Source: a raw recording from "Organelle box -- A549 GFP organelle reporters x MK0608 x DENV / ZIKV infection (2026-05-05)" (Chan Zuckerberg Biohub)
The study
Live human A549 lung adenocarcinoma cells carrying one GFP organelle marker and one mCherry virus reporter are imaged with or without dengue or Zika virus, and with MK-0608, an inhibitor of viral genome replication, or DMSO vehicle.

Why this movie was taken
It is one of 16 fields of the uninfected, 30 µM MK-0608 well, a no-virus drug control; DMSO fields are in well C2. Top left: GFP-TOMM20 (mitochondrial outer membrane), maximum projection that may not span the cell depth. Top right: label-free phase, one plane. Bottom left: mCherry pAL40, a DENV infection sensor; from general knowledge, such sensors are anchored in the endoplasmic reticulum and move into the nucleus when cut by the viral protease. Bottom right: merge, GFP green, mCherry magenta. Spinning-disk confocal, 0.353 µm per pixel. Four frames, at 0, 6, 12 and 18 h after the first frame; time of drug addition is not stated. Cells can move, divide or detach unseen between frames. Fluorescence has gamma 0.7 and fixed contrast, may saturate, and is not corrected for bleaching, drift or focus. Fields of one well may overlap and are not independent replicates.

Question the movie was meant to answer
Without virus but with MK-0608, do the mitochondria, the sensor signal and the cells change over 18 h, and if so how?

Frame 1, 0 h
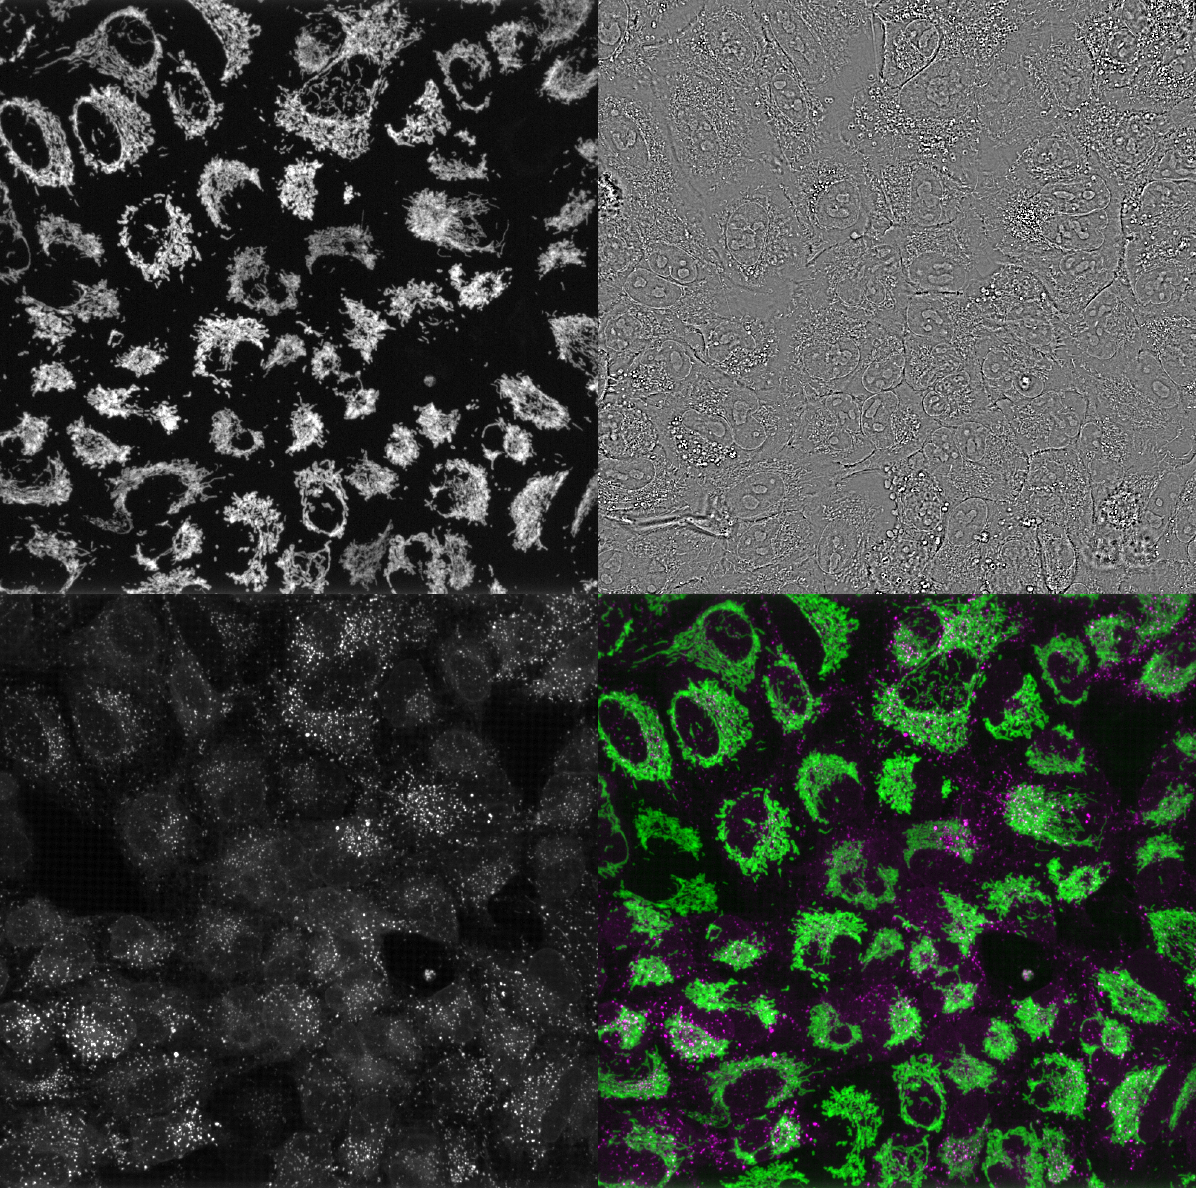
These A549 cells, an epithelial-like lung carcinoma line, carry two reporters. GFP-TOMM20, part of the outer-membrane complex that imports proteins, outlines mitochondria, whose shape reflects the balance of fusion, fission and transport along microtubules; it does not report membrane potential. The mCherry sensor should stay outside nuclei unless dengue protease cuts it; a published reporter of this ER-anchored design behaves that way [PMC9640912]. MK-0608, 7-deaza-2'-C-methyladenosine, blocks flavivirus replication through the viral polymerase [PMC4862633]. With no virus to block, this well tests the drug's effects on the host; the triphosphate of the related 2'-C-methyladenosine also stops mitochondrial RNA polymerase in vitro [PMC3499576], so mitochondria are a sensible place to look for toxicity.

The cells form a nearly confluent, well-spread layer with distinct nuclei and nucleoli. Most keep dense mitochondria as a crescent, cap or ring beside the nucleus; some extend long tubules, and others hold short rods or beads, a mixture usual for this kind of culture. The sensor is a dim haze with bright puncta whose number varies greatly between cells. The haze also faintly covers and rims many nuclei, as sensor in the nuclear envelope and overlying ER would, and no nucleus is filled brightly. The puncta are probably sensor in lysosomes, where mCherry resists degradation, or aggregates. A small refractile body, strong in mCherry and weaker in GFP, lies against a nucleated cell that carries little of either reporter, and is probably a dead-cell remnant. Since drug timing is unknown, this may not be an untreated baseline.

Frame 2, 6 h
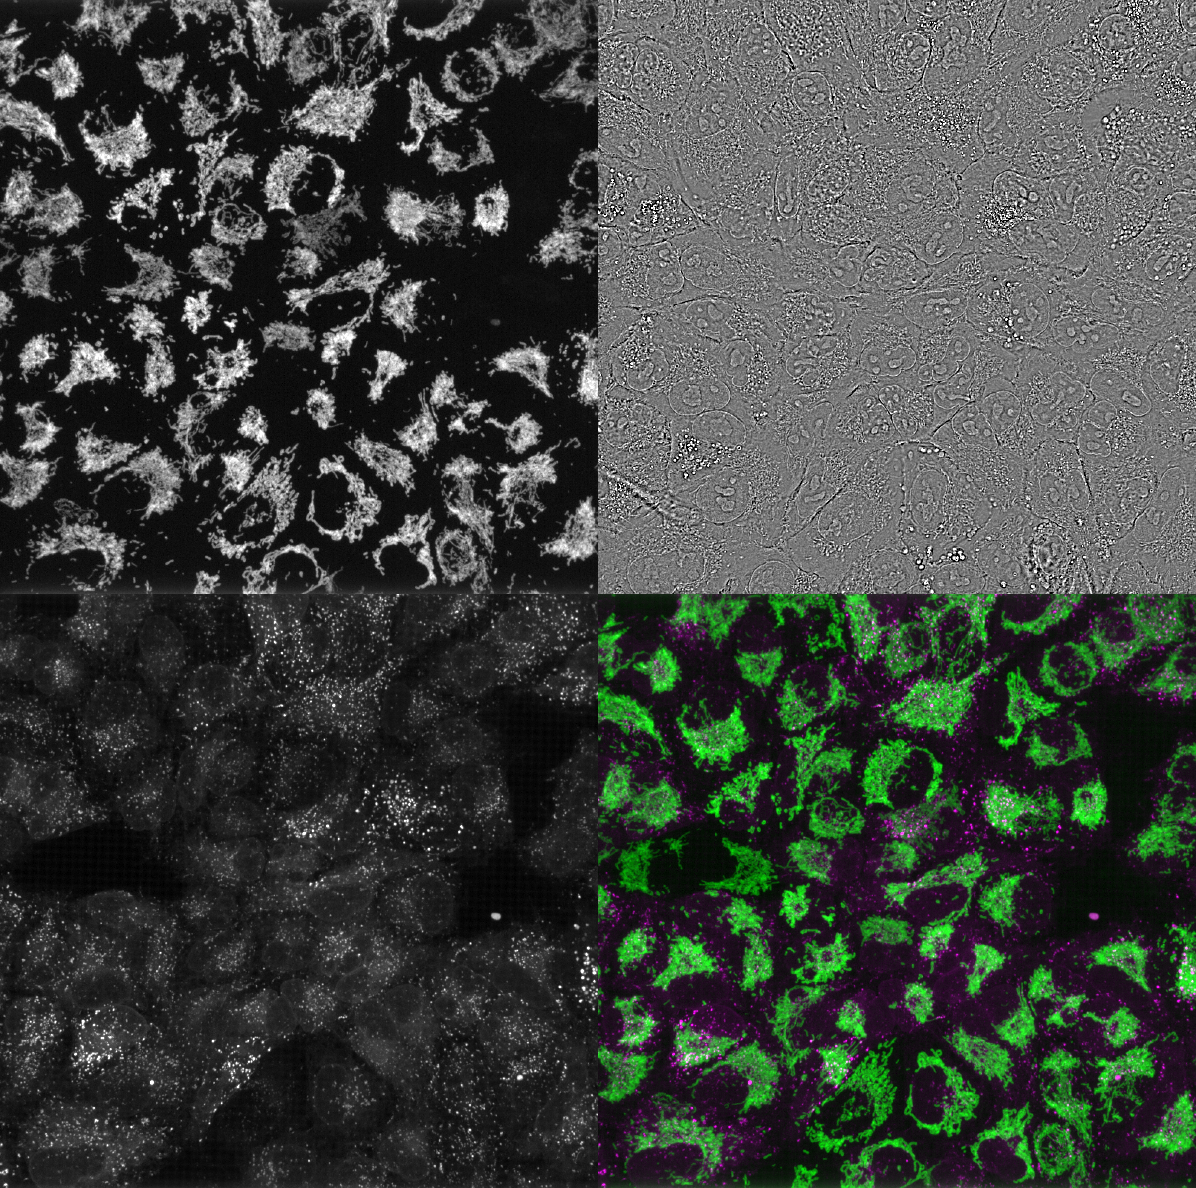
The cells stay spread and keep rearranging within the layer, with no sign of acute drug toxicity over these 6 h. Many perinuclear mitochondrial caps have changed shape or neighbours, probably through crawling and microtubule-based transport. Tubules and short rods still coexist, without a layer-wide shift to fragments, swelling or collapse, so any effect on mitochondrial transcription has not visibly altered mitochondrial shape; this does not test respiration.

The sensor remains haze and puncta, with no clear nuclear accumulation, consistent with absent viral protease. Two punctum-rich cells, each apparently in nearly the same place, remain punctum-rich, suggesting a lasting difference between cells in expression or turnover. Both are full of phase-visible granules in the same region, which favours vesicles such as lysosomes over loose aggregates but does not identify them.

The sensor-dark patches are occupied by cells: phase shows nuclei in them, and some contain TOMM20-labelled mitochondria while others show almost none. The culture therefore includes cells with little sensor and cells with little of either reporter. The small remnant, if it is the same body, has moved about 30 µm and lost roughly three-quarters of its GFP while keeping its mCherry, which fits mCherry's greater resistance to degradation.

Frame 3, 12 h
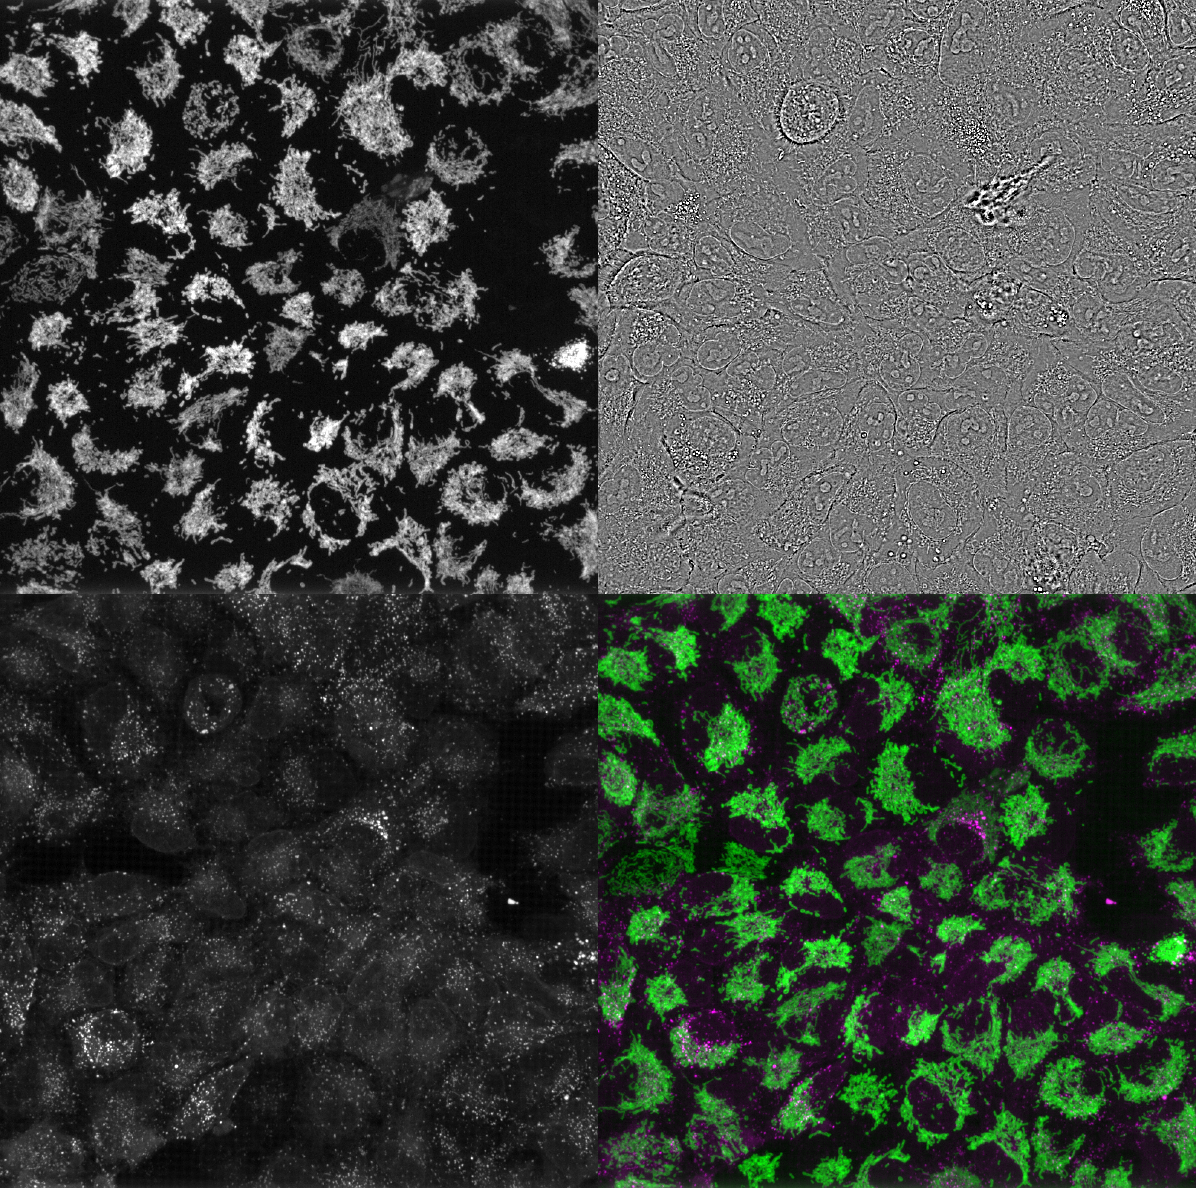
The layer is proliferating: one cell appears to be in mitosis. It has rounded up to about 21 µm across with a strong phase edge, its mitochondria are short and scattered around the cell, and the sensor is excluded from a central patch, probably the condensed chromosomes. Mitotic cells round through actomyosin tension and osmotic swelling [PMC7423972] and fragment and distribute their mitochondria [PMC8595210], so this is likelier than death. A second, sensor-poor cell bulges above its neighbours with mitochondria spread through it and no clear nucleoli, and may also be entering or leaving mitosis. MK-0608 evidently does not prevent mitotic entry, though two cells say nothing about rate.

A refractile, out-of-focus body with faint, blurred TOMM20 now lies near a punctum-rich cell's 6 h position. It is probably cell debris resting on the layer; a TOMM20-bright, punctum-rich cell is still present beside it, so nothing shows that the 6 h cell died. At the field's edge one cell packs short mitochondrial fragments, the brightest TOMM20 in the field, beside large sensor blobs; it could be stressed or simply expressing strongly.

Elsewhere the layer stays spread, with rods and tubules still mixed but on average slightly less elongated than at 6 h. The brightest sensor signal has dropped by about a fifth since 6 h while the haze is nearly unchanged, as turnover of stored sensor or bleaching with resupply could produce. No clear nuclear accumulation appears.

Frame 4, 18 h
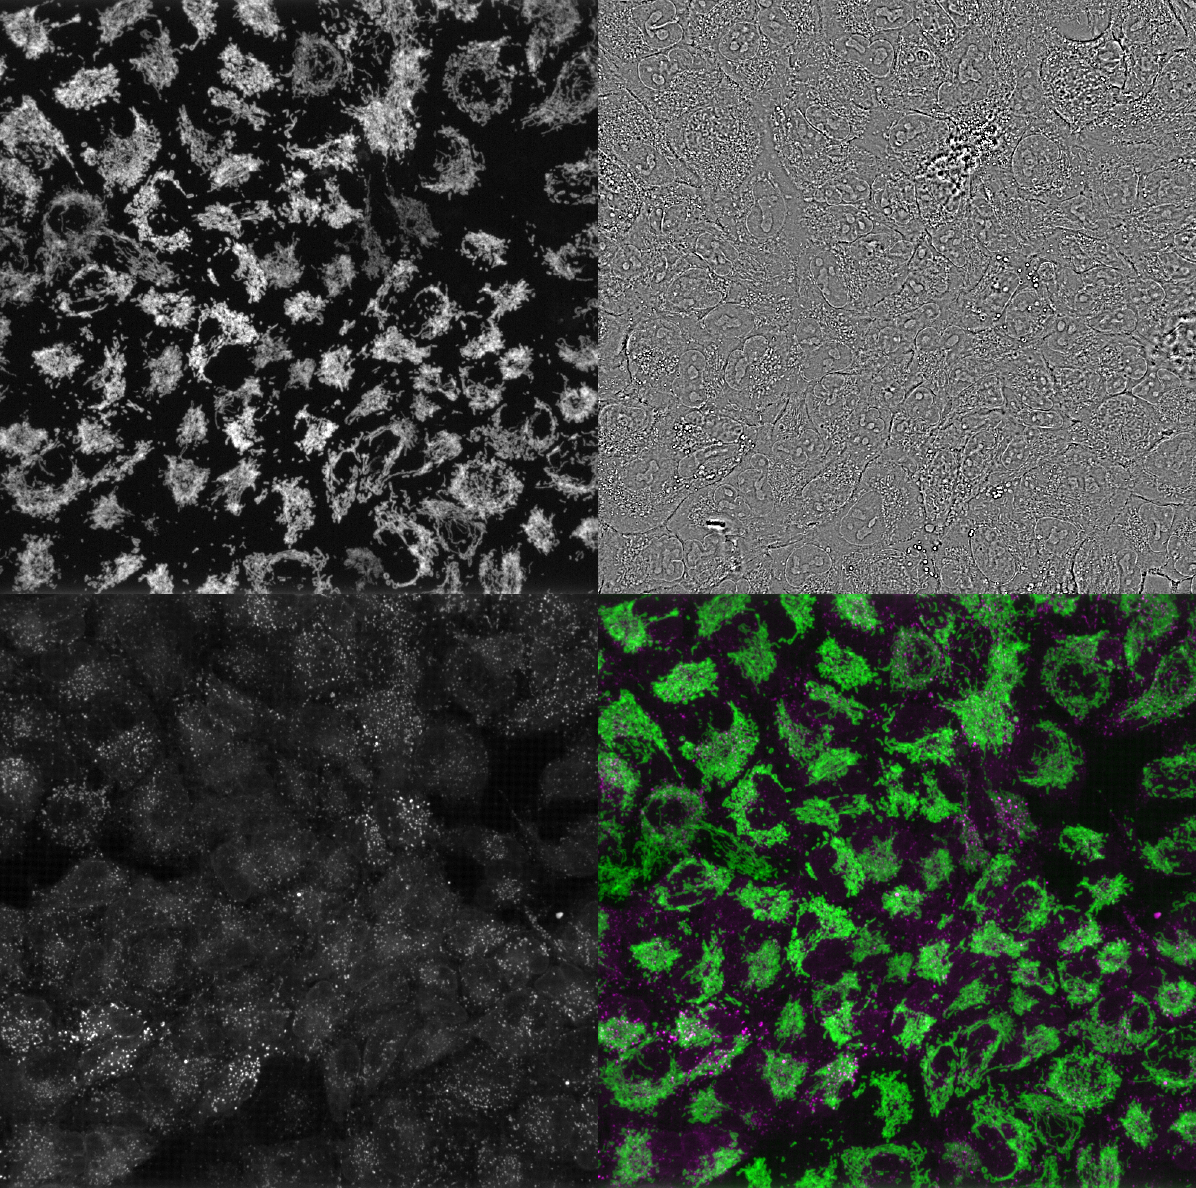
The cells remain a living, rearranging and denser layer: TOMM20-labelled area has risen from about 31% of the field at 0 h to 37%. Mitochondria in several cells now look short and beaded, with small ring-like profiles, while neighbours still have long tubules. Because TOMM20 marks only the outer membrane, a ring could be a curled mitochondrion or a swollen one with a dark interior. The loss of elongated texture is small and gradual, about 6% since 0 h, and vehicle fields lose as much over the same hours, so this shift is not evidence of a drug effect. Growing density, repeated illumination or focus could cause it in both wells.

The rounded cell is no longer there; it probably divided or respread, though no daughters can be assigned. Elsewhere, two punctum-rich cells lie side by side where a single punctum-rich cell sat from 0 to 12 h, so that cell may have divided and shared its puncta, although a neighbour moving in would look alike. The refractile material persists as a broader, out-of-focus patch close by, as debris lying on the cells would. The edge cell with very bright mitochondria is gone from view, its fate unseen.

The sensor still shows no clear nuclear accumulation. Its brightest signal is about 30% lower than at 0 h with the haze undiminished, and vehicle fields dim similarly. Over 18 h, this field shows no widespread death or mitochondrial collapse.

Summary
A549 cells maintain their mitochondria by balancing fusion, fission and transport along microtubules, and GFP-TOMM20 outlines the resulting shapes. The mCherry sensor should enter nuclei only after viral protease cuts it. At 0 h the cells form a nearly confluent layer with perinuclear mitochondrial caps or rings, mixed tubules, rods and some beads, and a sensor haze with bright puncta; some cells carry little of either reporter. By 6 h the caps have changed shape and neighbours, probably through crawling and organelle transport, without collapse. At 12 h one cell is rounded, with dispersed mitochondria and a sensor-free centre, probably in mitosis; a second bulging cell may also be dividing, and a refractile body, probably debris, lies on the layer. By 18 h the round cell is gone, its outcome unseen, and a punctum-rich cell elsewhere may have become two. The layer is denser, with more beaded or ring-like mitochondria in several cells, distinct nucleoli and no clear nuclear sensor.

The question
Yes, modestly, but nothing seen sets the drug apart from vehicle. Mitochondria rearrange at every interval and keep mixed shapes; their elongated texture falls by about 6% over 18 h in this field, by 4-10% across three drug fields and by about 7% in each of three DMSO fields. The brightest sensor signal falls by about 30% here and by 25-30% in DMSO, while the haze does not fall. No frame shows clear nuclear accumulation, as expected without protease, although many nuclei carry faint haze in both wells and a weak nuclear signal could be missed. The cells stay spread and the TOMM20-labelled area grows from 31% to 37%, with one probable mitosis and no widespread death. In another drug field a rounded cell at 12 h is followed by an apposed pair nearby at 18 h, probably a completed division. This argues against gross toxicity, but not against impaired respiration or slower growth: the DMSO fields mostly began sparser, so growth rates cannot be compared. There is one well per condition, and the time of drug addition is unknown.

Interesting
1. Mitochondria become slightly shorter and more beaded with time, with and without MK-0608. The shared drift points to culture density, illumination or focus rather than reduced mitochondrial transcription. I am fairly confident of the drift, and have low confidence in any cause. Fields matched for density, a low-light control, a matrix marker, mitochondrial transcript levels and oxygen consumption would test it, because mitochondrial RNA polymerase can be inhibited by the related 2'-C-methyladenosine triphosphate in vitro [PMC3499576] without a shape change being required.

2. Punctum-rich cells recur near the same places from 0 to 18 h, beside sensor-poor cells, some of which also lack TOMM20 signal. Lasting differences in transgene expression or lysosomal turnover could explain this, and sensor-poor cells would be blind spots for detecting infection. I am confident of the heterogeneity, less of cell identity. Frequent tracking, a lysosomal dye and sorting by sensor level would test it.

3. Nucleoli stay distinct in phase throughout, as they do in a DMSO field. Knocking down a polymerase I subunit in HeLa cells segregated nucleoli [PMC10081344], so the polymerase that makes ribosomal RNA was probably not severely blocked. Confidence is moderate to low, because one phase plane cannot show subtle changes. Nascent RNA labelling and fibrillarin staining, with a polymerase I inhibitor as positive control, would test it.

